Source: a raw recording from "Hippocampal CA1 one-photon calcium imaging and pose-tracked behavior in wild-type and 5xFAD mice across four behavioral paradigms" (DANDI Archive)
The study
A collection of 201 sessions from 47 wild-type and 5xFAD mice in three open-field paradigms and a contextual fear task, some with saline or MK-801, made for asking how CA1 cells represent place, movement, objects and context across days, genotypes and treatments.

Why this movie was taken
It is one routine session, not chosen for what it shows. A wild-type female, 6 months old, moves freely in a 44 x 44 cm arena with four fixed objects, day 3 of 4; no drug is mentioned. Dorsal CA1 is imaged through a GRIN lens with a head-mounted miniscope; GCaMP6s (AAV, CAG promoter) brightens as calcium rises in active neurons. Left: fluorescence, fixed contrast. Right: local dF/F above each pixel's 30th percentile, diffuse background removed, black 0 to white +29.3%; field-wide changes show only on the left. The clip is 59.43 s, from 218 s into the session; 178 frames, each averaging 10 (about 0.34 s), so fast events are blurred. Pixels 2.12 µm. Motion-corrected, lossy video with blocky texture; orientation may be rotated or mirrored. Scored behaviour: in a corner throughout, 2-s mean speed 0-1 cm/s, motionless 25.4-26.8 s. The mouse is not shown.

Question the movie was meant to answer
Which CA1 cells change in fluorescence, when and where in the field, and does this relate to the scored behaviour?

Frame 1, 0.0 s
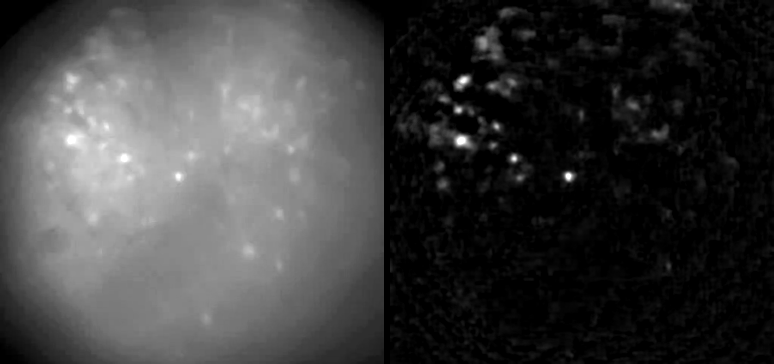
The tissue is dorsal CA1, where pyramidal cells pack into a thin sheet among sparser interneurons and glia. When a pyramidal cell fires, calcium enters through voltage-gated channels and binds GCaMP6s, which brightens quickly and fades over a second or more, so each transient outlasts its spikes and mostly reports bursts. The CAG promoter is not neuron-specific, so calling the compact spots pyramidal somata is probable, not proven. In other work, CA1 cells fire at preferred places during running, whereas during rest subsets fire together in sharp-wave ripples, which are too brief to resolve here. This mouse stays nearly still in one corner, so the recording mainly probes activity at rest, with little change of place to drive it.

At the start, a sparse subset already holds raised calcium. Several compact cells in the denser cluster stand well above their own baselines, as does one isolated cell toward the field's centre, while the opposite cluster shows only faint, diffuse elevation. Several cells beyond the clusters are bright in raw fluorescence yet absent from dF/F, so they are near baseline and their brightness probably reflects indicator level or resting calcium. The hazier patches may be out-of-focus cells or neuropil. One frame cannot show whether the active cells are rising or decaying, or whether they fired together.

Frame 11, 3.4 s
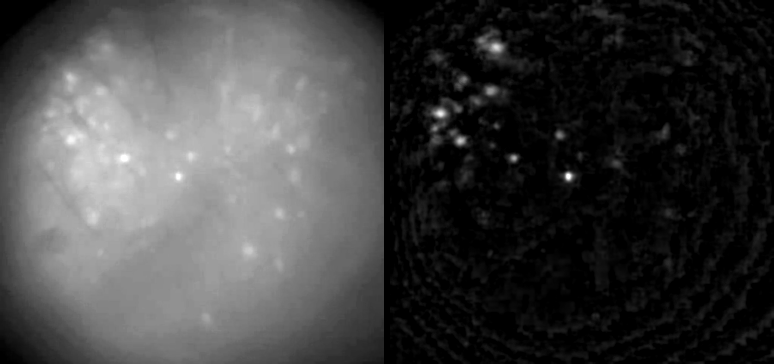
The cells that opened the clip were mostly past their peaks. Over about 2.5 s several compact cells in the denser cluster dim gradually, and the faint elevation in the opposite cluster also fades, as expected when calcium is pumped out and GCaMP6s releases it without enough new spikes. The isolated central cell stays near the display ceiling, but its contrast in raw fluorescence already slips slightly and never climbs. A large transient that began before the clip and is decaying slowly would look like this, as would continued firing too weak to hold it up.

Between 2.7 and 3.4 s a different subset switches on: one cell at the denser cluster's margin, another within it, one in the formerly hazy patch beyond it, and a weaker cell near the central one. They rise while their neighbours hold or fade, which argues against a focus shift. Onsets this close together in a near-still mouse could reflect shared input, such as a sharp-wave ripple, but without field potentials, and at this time resolution, chance overlap remains possible.

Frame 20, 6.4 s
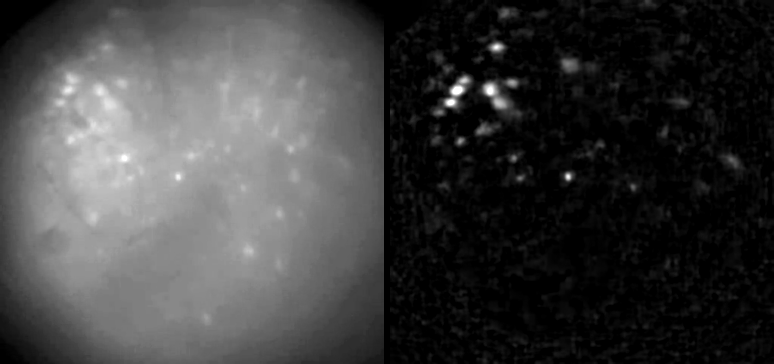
Activity in the denser cluster passes to a new group of cells while the 3.4 s group winds down. The margin cell fades steadily, and the weak cell near the central one has lost about half its signal by 5 s, consistent with calcium clearance without enough renewed firing. One cell in the cluster brightens by 4.0 s, peaks near 4.4-4.7 s, then declines, the rise and first decay of a single transient.

The strongest recruitment comes late. From about 5.4 s, two small groups of neighbouring cells climb, most steeply near 6.0 s, and also stand out in raw fluorescence. Their rises are staggered, one cell leading its neighbour, suggesting repeated bursts over about a second more than one brief ripple; scattered light may exaggerate how tightly they cluster. The cell beyond the cluster dims, then rebrightens near 6.0 s, probably firing again. A diffuse patch outside the cluster joins at 6.4 s, possibly an out-of-focus cell.

The central cell continues a smooth decline with no new rise, so it is probably clearing calcium rather than bursting. With the mouse still cornered, changing position cannot readily explain this turnover.

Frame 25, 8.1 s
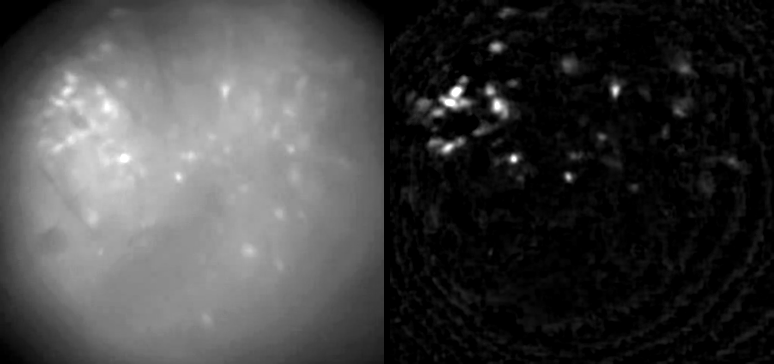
A broader co-activation now reaches both clusters. Until about 7.1 s the cells recruited earlier mostly hold or slowly fade. Between 7.1 and 7.7 s, cells at the denser cluster's outer edge, a group along its far side and a compact cell toward the field's centre all brighten. In the opposite cluster, so far nearly quiet, one cell goes from near baseline to clearly active, with weaker hazy patches nearby. By 8.1 s most have levelled off, as expected if a brief burst of firing loaded calcium faster than cells can clear it.

Near-simultaneous onsets in separated groups make scattered light an unlikely sole cause. This is one of the clip's densest sets of onsets, so shared input is plausible, though chance overlap is not excluded. A sharp-wave ripple is one candidate; in other work CA1 ensembles also synchronise outside contralaterally recorded ripples, locked to theta, in still as well as moving mice [PMC12517686]. Within the denser cluster, one cell dims as its neighbour strengthens, and the central cell keeps fading, so recruitment is selective. The dark gap among the bright cells does not dim in raw fluorescence, so it probably comes from background subtraction and is not evidence of inhibition.

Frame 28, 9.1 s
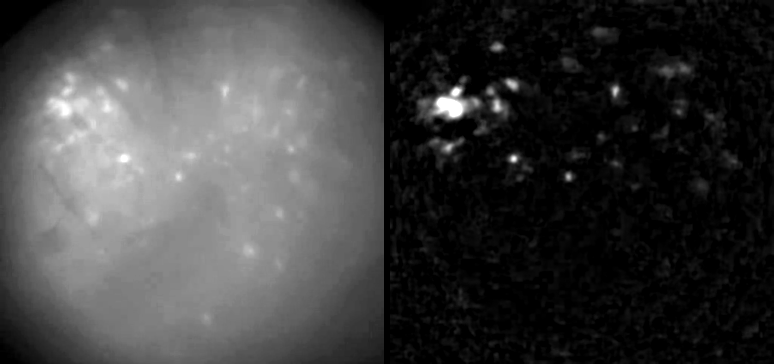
Firing narrows from the broad co-activation to one focus in the denser cluster. Between 8.4 and 9.1 s a cell, or a few touching cells, beside those already active climbs steeply past the dF/F ceiling and brightens in raw fluorescence too. A rise sustained over successive frames suggests repeated bursts loading calcium faster than it is cleared. Saturation and scattered light merge the neighbours, so how many cells take part is uncertain. A cell at the cluster's inner edge, only faint at 8.4 s, also switches on by 8.7 s and keeps brightening.

Meanwhile, the far-side group and other inner-edge cells fade gradually, as does the bright cell of the opposite cluster, consistent with calcium clearance after the earlier event. The compact cell beyond the cluster loses only about a tenth of its signal in this second, and the central cell continues its smooth decline; slow clearance explains both without new firing. These opposing changes argue against a focus shift. The new onsets lag the broad event by about a second, so they probably reflect a separate or prolonged local drive, not one brief ripple.

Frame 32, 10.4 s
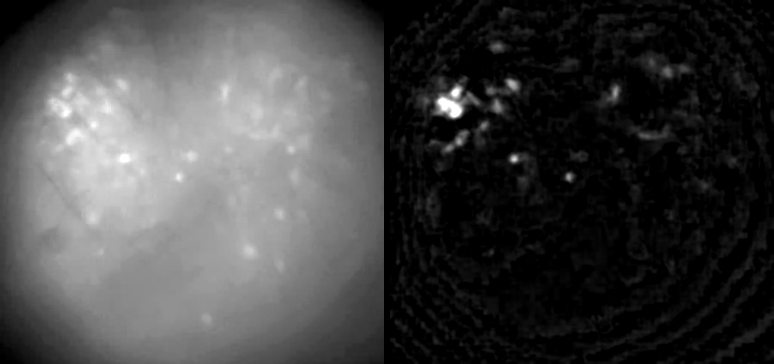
The focal burst holds, then begins to wane, while the whole field brightens. The strongly active focus stays above the dF/F ceiling, but by 10.4 s its saturated core contracts into two lobes beside a smaller bright neighbour. This suggests at least two closely packed cells, with calcium clearance starting to exceed new entry. The far-side group dims further, while the compact cell beyond the cluster and the central cell keep decaying slowly.

Two spots along the cluster's inner and near edges become distinct, one by 9.7 s and another at 10.1-10.4 s, probably late recruits.

Raw fluorescence rises by roughly 6-8% in both clusters and also in tissue with almost no active cells. A change that broad is unlikely to come from these cells' firing; blood volume, illumination or diffuse out-of-focus fluorescence could each produce it. The concentric bands in dF/F come and go with this field-wide brightness. Steady cells stay within about a micrometre and keep their contrast, so no clear tissue shift is detected. The elongated patch newly visible in the opposite cluster is weak and diffuse, and therefore less secure evidence of firing.

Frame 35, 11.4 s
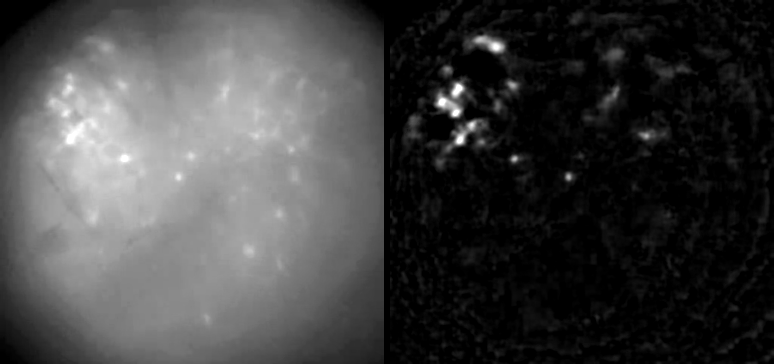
Firing in the denser cluster shifts from the earlier focus to two other groups. The focus drops out of saturation and separates into two lobes beside their still-bright neighbour, strengthening the case that several cells were merged there, and its fading fits calcium clearance outpacing renewed entry. The near-edge group climbs through 11.1 s and then rises more slowly or holds. At the cluster's far end an elongated patch rises until 11.4 s, brightest at one end. That bright end is the same site that switched on at 3.0 s and again near 6.0 s, so one cell has probably burst for a third time; the rest of the patch is probably an adjoining, partly out-of-focus cell.

The isolated central cell and other steady cells keep their position and sharpness while these groups strengthen, so the near-edge recruits are probably firing. The field as a whole is meanwhile dimming back, and the bands fade with it.

The staggered rises suggest sequential local recruitment over about a second, rather than one synchronous volley. The dark zones beside the brightest cells probably come from background subtraction.

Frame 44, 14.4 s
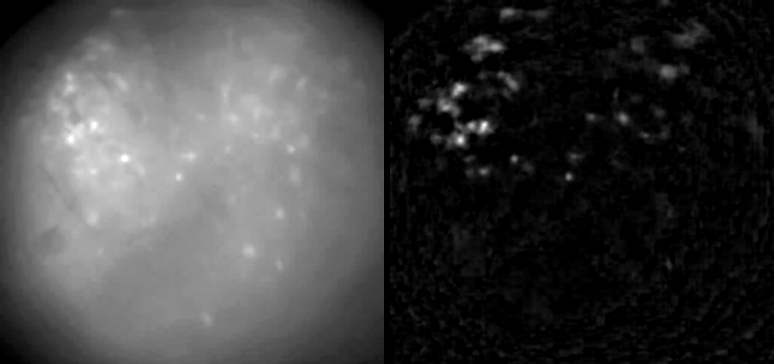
Activity in the denser cluster is mostly winding down, but single cells replace their fading neighbours. The former focus rebrightens slightly around 12.1 s, so its cells probably fired again, then it fades steadily from 12.8 s. The bright end of the far-end patch fades over several seconds, a decline that fits calcium clearance with little renewed firing. The other end nearly doubles between 12.8 and 13.4 s before it too declines, so a second cell there has probably fired, which is why the patch broadens.

In the near-edge group, a cell that is weak at first rises from 12.8 s, is bright by 13.4 s and stays so to the end, also standing out in raw fluorescence. The middle cell beside it peaks at 12.1 s and then dims, so the group's cells take turns, consistent with separate bursts from different cells. A faint pair nearby, seen from 13.4 s, and a hazy patch by the central cell, from 12.4 s, are weaker candidates.

In the opposite cluster, the elongated patch fades while other weak spots appear between 14.1 and 14.4 s. Steady cells do not move, so these are probably small or out-of-focus transients rather than a tissue shift.

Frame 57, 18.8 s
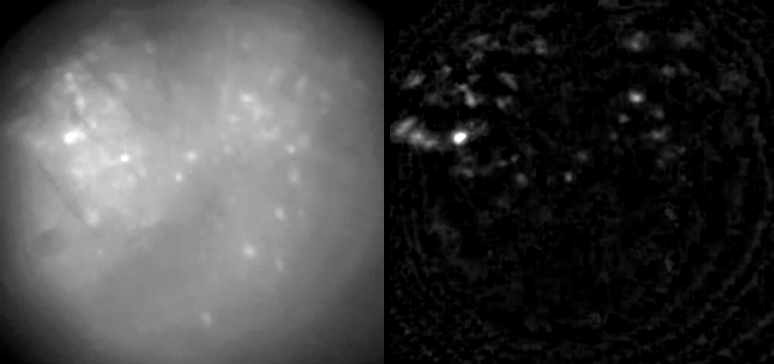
Activity first subsides in the denser cluster, then concentrates in one strongly active cell as the opposite cluster becomes more active. From 14.4 to 16.8 s the near-edge and far-end cells fade over seconds, consistent with calcium clearance without enough renewed firing.

One near-edge cell fades with its neighbours, then reverses: it climbs from 17.5 s and exceeds the dF/F ceiling by 18.8 s, brightening in raw fluorescence too. A rise over more than a second suggests repeated bursts, although a touching neighbour could contribute. In the opposite cluster, two separate compact cells are bright by 16.8 s; one then weakens while the other, which peaks near 17.1 s, stays clearly active, so their firing is only partly shared.

At the field's rim beside the reactivated cell, a hazy elongated patch appears faintly at 18.1 s and strengthens by 18.8 s, also in raw fluorescence. It could be out-of-focus cells or neuropil. The rim bands are strong because the whole field is bright, and steady cells show no displacement, so a tissue shift is not needed to explain the patch.

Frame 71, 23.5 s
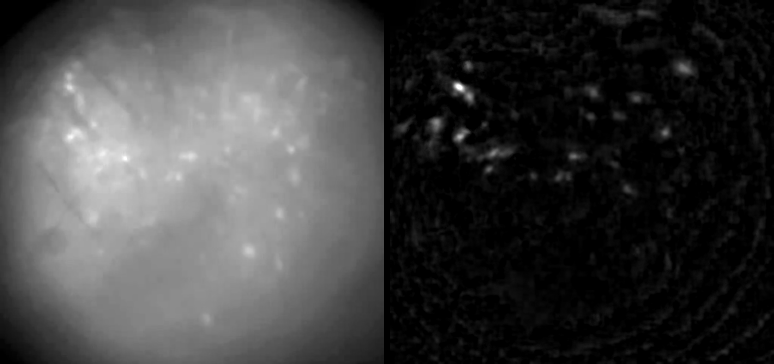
A new set of cells replaces the single dominant cell. The reactivated near-edge cell stays above the dF/F ceiling through 20.5 s, broadening as if a touching neighbour contributes, then fades over about three seconds, consistent with calcium clearance outpacing entry. The bright cell of the opposite cluster has fallen to about half its peak by 20.5 s.

Between 20.5 and 21.2 s, one cell elsewhere in the denser cluster and another cell or pair between the clusters brighten sharply, with weaker spots. They lie too far apart for scattered light to link them; shared input, perhaps a ripple, is possible, as is chance overlap. By 21.8 s a cell touching the first joins it; this pair then dims slowly, while the inter-cluster signal fades faster, probably because it fires less afterward.

By 22.8 s, a hazy elongated patch within the denser cluster and an outer cell of the opposite cluster appear, so recruitment continues after the initial volley. The patch may be neuropil or out-of-focus cells. With the mouse still cornered, this turnover again lacks an obvious positional cause.

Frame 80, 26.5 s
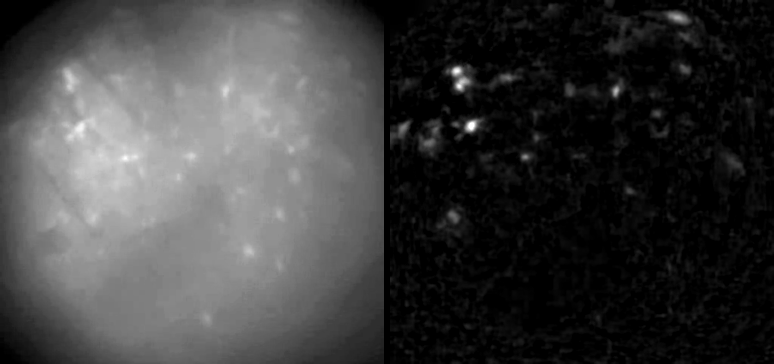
A new co-activation builds as the last one clears. Through 24.8 s the hazy patch within the denser cluster, the inter-cluster spots and the outer cell of the opposite cluster fade gradually, consistent with calcium clearance without enough renewed firing. The first cell of the earlier pair stays bright longer than its companion, so it probably kept firing.

Two faint cells at the outer edge appear by 24.5 s, and an inner-edge cell by 25.5 s. Then, between 25.5 and 26.2 s, an outer-edge group and a cell beside a fading neighbour brighten sharply, and a cell in the opposite cluster rises more weakly. The cell beside the fading neighbour is the near-edge cell that peaked at 12.1 s, firing again at the same position. By 26.5 s a signal at the rim beyond the opposite cluster is also climbing steeply; its hazy outline suggests an out-of-focus cell.

The steep onset falls within the scored motionless bout (25.4-26.8 s). Ripple-related drive is plausible, but similar events occurred outside it, so one coincidence shows no link.

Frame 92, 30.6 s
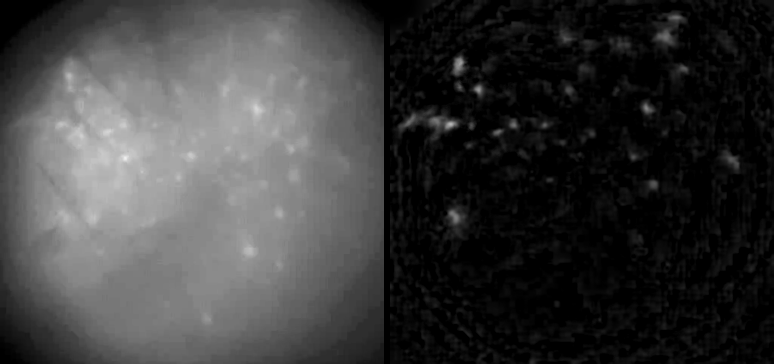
Firing passes through the denser cluster in successive small groups. The bright cell that joined at 25.5-26.2 s begins to fade by 27.9 s, as expected when calcium clearance outpaces new entry. The rim signal beyond the opposite cluster peaks at 26.9 s and takes over two seconds to halve, as the compact cells do, so it is probably a real, out-of-focus transient. Meanwhile the outer-edge pair gains a third lobe by 27.9 s, probably another touching cell, and its original lobes weaken.

By 28.5 s two cells flanking the fading one have switched on, with a weaker cell nearby. One flanking cell peaks around 29.0 s. By 29.9 s the recruitment is wider: a cell next to the outer-edge group, a compact cell in the opposite cluster and a hazy patch beside the rim signal all brighten, the compact cell clearly in raw fluorescence too. These staggered onsets suggest repeated drive to different subsets rather than one volley; several ripples could do this, but none is measured. They follow the scored motionless bout, so recruitment does not depend on complete immobility.

By 30.6 s most signals have weakened. Several faint spots appear at the same time; they are too weak to count as firing with confidence.

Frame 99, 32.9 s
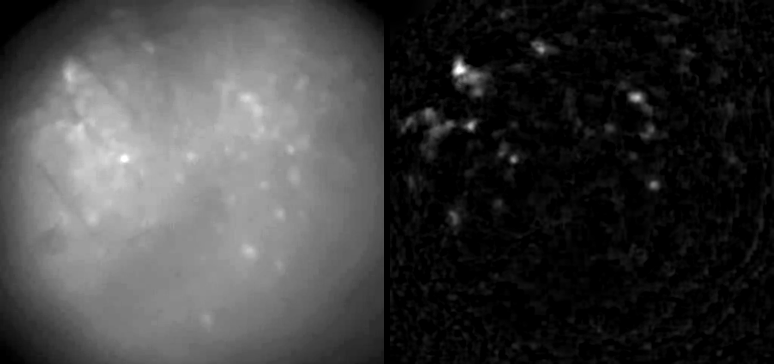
A near-synchronous recruitment in both clusters follows about a second of decay. Through 31.6 s most earlier signals weaken slowly, as calcium clearance predicts, although one compact cell of the opposite cluster is already rising. Between 31.6 and 32.2 s, the outer-edge group of the denser cluster brightens, as do a small inner cell, very bright in raw fluorescence, a patch beyond the cluster toward the rim and a cell in the opposite cluster. Most then hold or dim slightly by 32.9 s, suggesting a short burst of firing; shared drive such as a ripple is possible but untested.

Within the outer-edge group the brightest point moves by about 13 µm, from the third lobe of the earlier group to the cell beside it. Steady cells elsewhere neither move nor lose contrast at this moment, so firing has probably passed from one neighbour to the next rather than the tissue shifting. The small inner cell and the opposite-cluster cell are compact and rise over one or two frames, as genuine activations do. The hazy tissue around the outer-edge cell and the rim patch remain less secure, because overlapping out-of-focus cells could reshape them.

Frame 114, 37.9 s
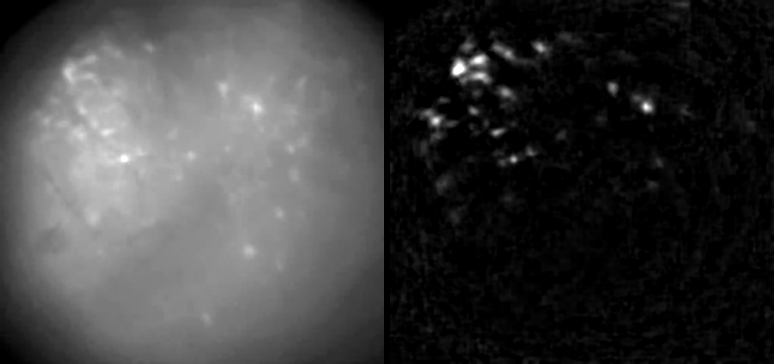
Firing comes in three waves after the synchronous event. First, between 32.9 and 34.2 s, an elongated group at the denser cluster's rim side flares, one lobe leading its neighbour by about 0.7 s, while an inner pair also brightens. The outer-edge cell dims through 34.6 s, as calcium clearance predicts.

It then reverses and is past the dF/F ceiling by 35.6-36.3 s, so it probably fired repeated bursts. The small inner cell follows a similar course, fading until 35.6 s and rebrightening by 36.3 s. In the opposite cluster, activity passes to a neighbouring cell, very bright by 35.6 s, while a second compact cell nearby strengthens by 36.3 s. These closely spaced rises suggest extended or repeated shared drive; ripples remain only a possibility.

The third wave fills the denser cluster between 36.6 and 37.9 s. One lobe of the rim-side group and one of the inner pair fire again at the same positions, other cells join, and separate lobes appear beside the outer-edge cell, the last by 37.6-37.9 s. Steady cells neither move nor sharpen, so most of these spots are probably firing cells rather than a focus change. The opposite cluster's bright cells only decline slightly.

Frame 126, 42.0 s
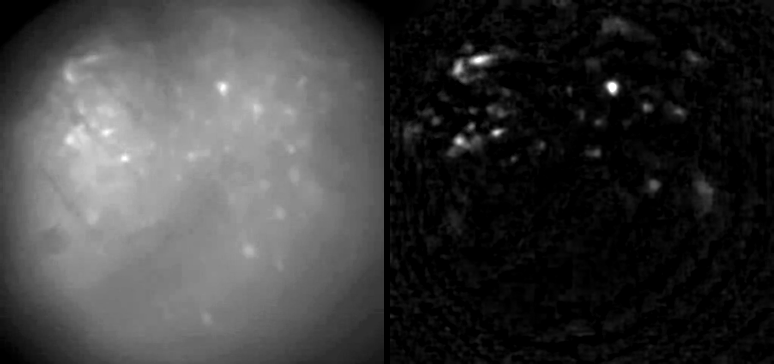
CA1 activity passes through three successive small recruitments while the earlier event clears. The sharp spots of 37.9 s fade over one to two seconds at mostly fixed positions, as does, more slowly, the bright cell of the opposite cluster. This fits calcium clearance after real firing.

By 39.3 s a knot of neighbouring cells inside the denser cluster and an isolated cell between the clusters switch on together; the isolated cell then fades. By 40.6 s an elongated signal beside the dimming outer-edge cell peaks, and a cell beside the knot reverses its decline, so both probably fired anew.

Between 40.6 and 41.3 s, a faint compact cell in the opposite cluster jumps past the dF/F ceiling and holds, bright in raw fluorescence too. It also fired near 36 s, so this is a second and stronger burst. Its neighbour keeps fading, so this is probably a strong burst in one cell, not a shared volley or focus change. The weak, hazy signals at 42.0 s are less secure, because they are diffuse and barely above the background.

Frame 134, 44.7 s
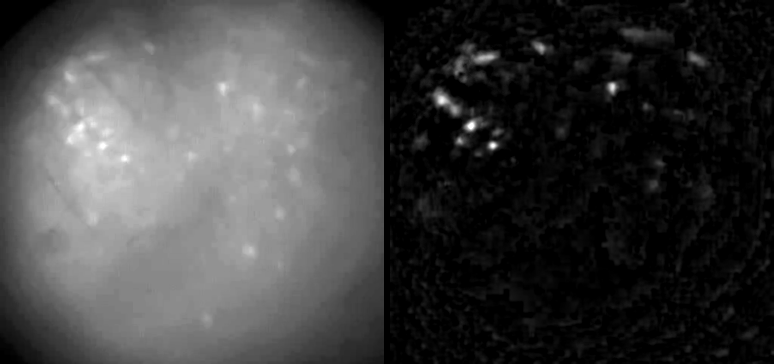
Firing in the denser cluster passes to two neighbouring cells, and a wider recruitment then follows. From 42.3 to 43.6 s these two cells climb over about a second and stay bright to 44.7 s, while adjacent cells dim or change little. The rise suggests repeated bursts in selected cells, and these opposing changes argue against a uniform focus shift. One of the two is the near-edge cell that already fired at about 12, 26 and 39.6 s, so the same cells return to the active set. The opposite cluster's strongly active cell leaves saturation slowly, as expected for calcium clearance after its burst.

Between 43.6 and 44.3 s, a cell at the denser cluster's margin and another near the rim between the clusters switch on, both visible in raw fluorescence. The elongated outer-edge signal rebrightens slightly as its neighbouring lobes fade, and a weaker patch appears at the opposite cluster's far side. This spread allows shared input, possibly a ripple, but does not establish it. By 44.7 s the marginal signal gains a clearer second lobe, probably a touching cell. The rim patches are hazy and may be out-of-focus cells or neuropil.

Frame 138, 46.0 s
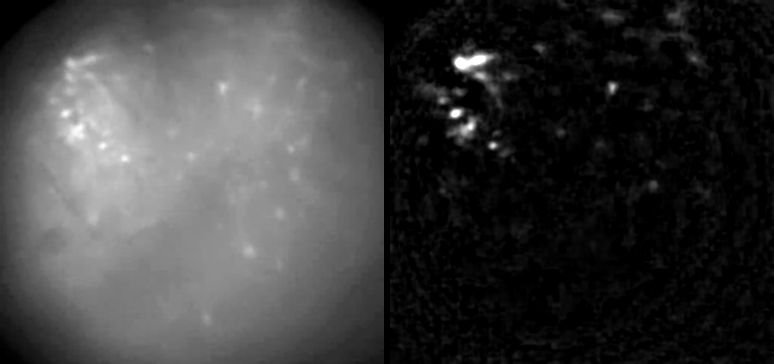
The denser cluster's outer part now fires most strongly, while the wider recruitment winds down elsewhere. A compact outer-edge cell brightens by 45.0 s and passes the dF/F ceiling by 45.3-45.7 s; it sits where the outer-edge group's third lobe appeared at 27.9 s, so it is probably the same cell firing again, more strongly. The adjoining elongated signal, steady or dimming until 45.0 s, then joins it in saturation, and both brighten in raw fluorescence. This staggered rise suggests repeated bursts in at least two neighbours, although scattered light may exaggerate the second.

The marginal signal's second lobe strengthens and saturates by about 45.3 s, so it is probably a separate firing cell. Its companion halves in about 0.7 s, faster than the roughly 2 s typical of this field. A very short burst could explain this, and background subtraction around the brighter neighbours may exaggerate it; steady cells show no shift. The faint curved band extending inward from the outer edge could be neuropil or a process. Of the two neighbouring cells, one blurs into adjacent signal and the other dims slightly, while the opposite cluster's compact cell holds its position and fades only modestly.

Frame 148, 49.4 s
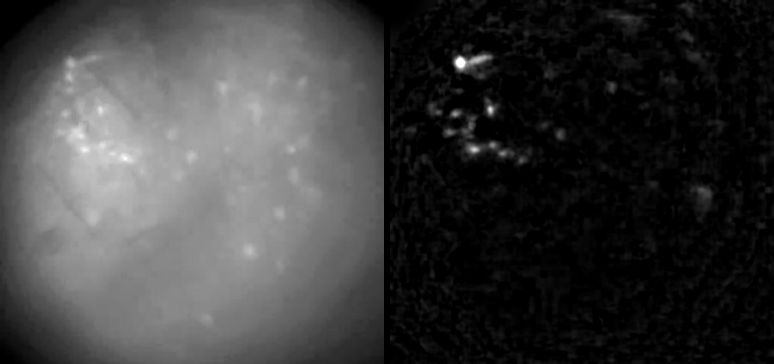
Firing in CA1 shifts from the outer edge of the denser cluster to its inner side, in two steps. Between 46.7 and 47.7 s, a compact inner cell, a pair just beyond the cluster and a cell at its near edge brighten together; shared input, perhaps a ripple, is possible but untested. The pair then fades fastest, while the inner cell stays bright longer, probably because it fires more. By 48.3 s a row of adjoining near-edge cells is active, and its farthest member strengthens until 48.7 s, so recruitment is staggered.

The outer-edge cell looks unchanging in dF/F only because it is above the display ceiling. In raw fluorescence it peaks at 46.7-47.0 s and loses about a quarter of its contrast by 49.4 s, so calcium is already falling, slowly. Its elongated neighbour fades faster, from about 48.3 s, supporting two separate sources. The marginal cell and the earlier neighbouring pair decline over seconds, as calcium clearance predicts. The curved band disappears by 47.7 s while these cells keep their positions, so it was probably transient neuropil or out-of-focus signal. A hazy patch in the opposite cluster, strongest around 48.7 s, is less secure.

